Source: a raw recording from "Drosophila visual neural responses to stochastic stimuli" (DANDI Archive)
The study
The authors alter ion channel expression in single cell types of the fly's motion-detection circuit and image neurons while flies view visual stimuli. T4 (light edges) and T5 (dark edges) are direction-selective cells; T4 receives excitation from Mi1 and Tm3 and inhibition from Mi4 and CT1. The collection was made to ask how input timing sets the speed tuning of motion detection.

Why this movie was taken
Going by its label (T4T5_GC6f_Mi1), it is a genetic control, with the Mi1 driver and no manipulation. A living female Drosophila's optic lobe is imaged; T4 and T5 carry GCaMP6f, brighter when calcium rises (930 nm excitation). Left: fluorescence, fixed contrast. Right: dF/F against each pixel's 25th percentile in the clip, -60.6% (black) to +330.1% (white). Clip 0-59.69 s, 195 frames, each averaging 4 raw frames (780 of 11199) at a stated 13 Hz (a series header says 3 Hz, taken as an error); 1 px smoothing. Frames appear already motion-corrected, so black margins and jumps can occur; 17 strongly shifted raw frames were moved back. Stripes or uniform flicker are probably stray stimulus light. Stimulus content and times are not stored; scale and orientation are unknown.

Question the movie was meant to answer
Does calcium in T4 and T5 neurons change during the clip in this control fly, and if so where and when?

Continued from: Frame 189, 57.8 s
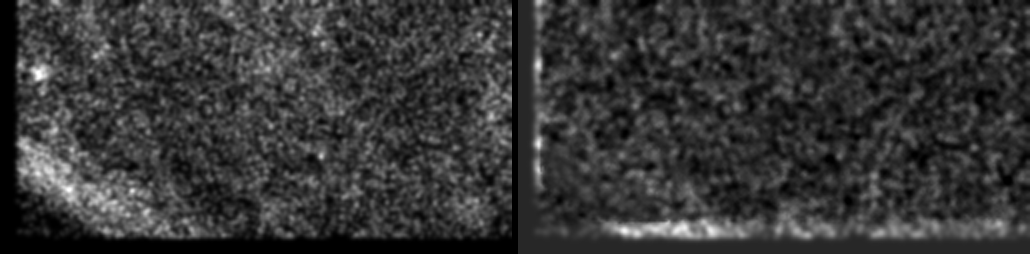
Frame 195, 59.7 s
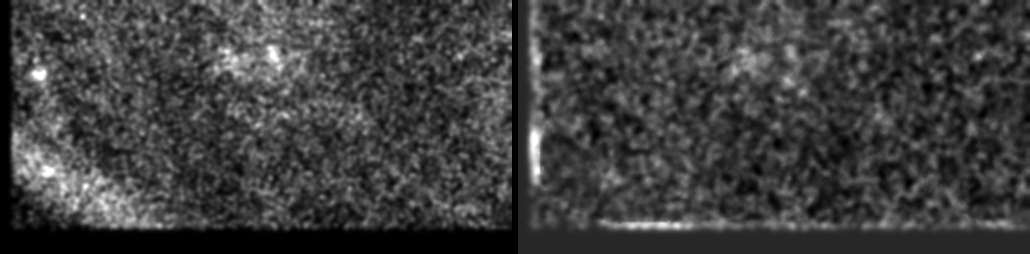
T4 and T5 arbors brighten in a fifth candidate calcium response, weaker than the four strong ones, after staying at noise level until 58.5 s. A faint oblique row rises at 58.8 s. A cluster of puncta with a diffuse rise follows at 59.1 s, then two short strands farther on at 59.4 s, and by 59.7 s a soft patch lies farther still, away from the end of the curved band.

Earlier sites dim as later ones brighten, as expected if an edge crossed successive retinotopic columns. The sweep follows much the same path as the first one, in the same direction and at a similar pace, 48 s later. The background is rising as it did then, so the same light edge has probably come round again, with T4 the likelier source. The band and its neighbouring spot move far less, and the rise begins before the larger correction shift at 59.4 s. Fading within 0.3 s is fast for GCaMP6f, so slight movement in depth may contribute.

The onset falls where a 12 s rhythm predicted, which supports a repeated stimulus. The clip ends before the decay can be followed.

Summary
T4 and T5 neurons compute the direction of light and dark edges. From other work, T4 responds to moving brightness increments and T5 to decrements, and each subtype feeds the lobula plate layer of its preferred direction (PMC5582866). Here their arbors were near rest for most of the minute and became active in five short bouts, 11 to 13 s apart.

The first ran from 10.5 to 12 s and crossed the field from the margin at the band's end to the opposite one. The second began at 22.5 s, spread to many arbors by 23.4 s, softened, and left a row that faded by 25.5 s. The third began beside the curved band at 33.2 s, peaked in a bright cluster at 33.8 s and swept the other way until 34.8 s. The fourth began at 46.2 s, peaked near 46.8 s and left a weak rise until about 51 s. The fifth began at 58.8 s and was unfinished at 59.7 s. The curved band also brightened at about 12 s and 33.2–33.8 s. Between bouts the whole field alternated between a dim and a brighter level, adding nearly the same amount to dim and bright tissue. That is probably stray display light.

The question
Yes, T4/T5 calcium very probably changes in this control fly. It rises in interior arbors at about 10.5–12, 22.5–25.5, 33.2–34.8, 46.2–51 and 58.8–59.7 s, and more modestly in the curved band at about 12 and 33.5 s. Three findings support visual responses over movement. Another control fly is active at nearly the same times, and its sweeps reverse direction in the same order. The bouts coincide with rises (first, third, fifth) or falls (second, fourth) of the stray light. The active sites travel far more than the tissue shifts. The large black strips are probably registration jumps, not brain movement. Movement in depth and focus changes still shape some details, such as the dips at 48.6 and 49.5 s. The stimulus itself is not stored, so edges are an inference. One control recording also cannot show what Mi1 timing does.

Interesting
1. The bouts look like a four-step cycle of about 48 s: light edge one way, dark edge the same way, light edge back, dark edge back. The fifth bout repeats the path, direction and pace of the first. I am fairly sure of the timing and the reversals, less sure of the direction of the second, and only moderately sure of edge polarity. Testing: compare the full recording with the stimulus log.

2. Sites depend on the presumed polarity and direction. The two light-edge bouts in the same direction overlap and the opposite one uses other sites, as layers with different preferred directions would. The two dark-edge bouts overlap although they travel oppositely, which that idea does not explain. Confidence is moderate for the first part and low for the second. Testing: label T4 and T5 separately, identify the layers and map all directions.

3. The curved band brightens in the first and third bouts, when the light rises, but not in the second or fourth. It could hold mainly light-edge-responsive processes, perhaps T4 dendrites in the medulla, or be a compartment whose high resting signal hides small changes. I am moderately sure of the contrast, not of the identity. Testing: identify the band anatomically and repeat light and dark edges with a calcium-insensitive red marker to exclude depth movement.

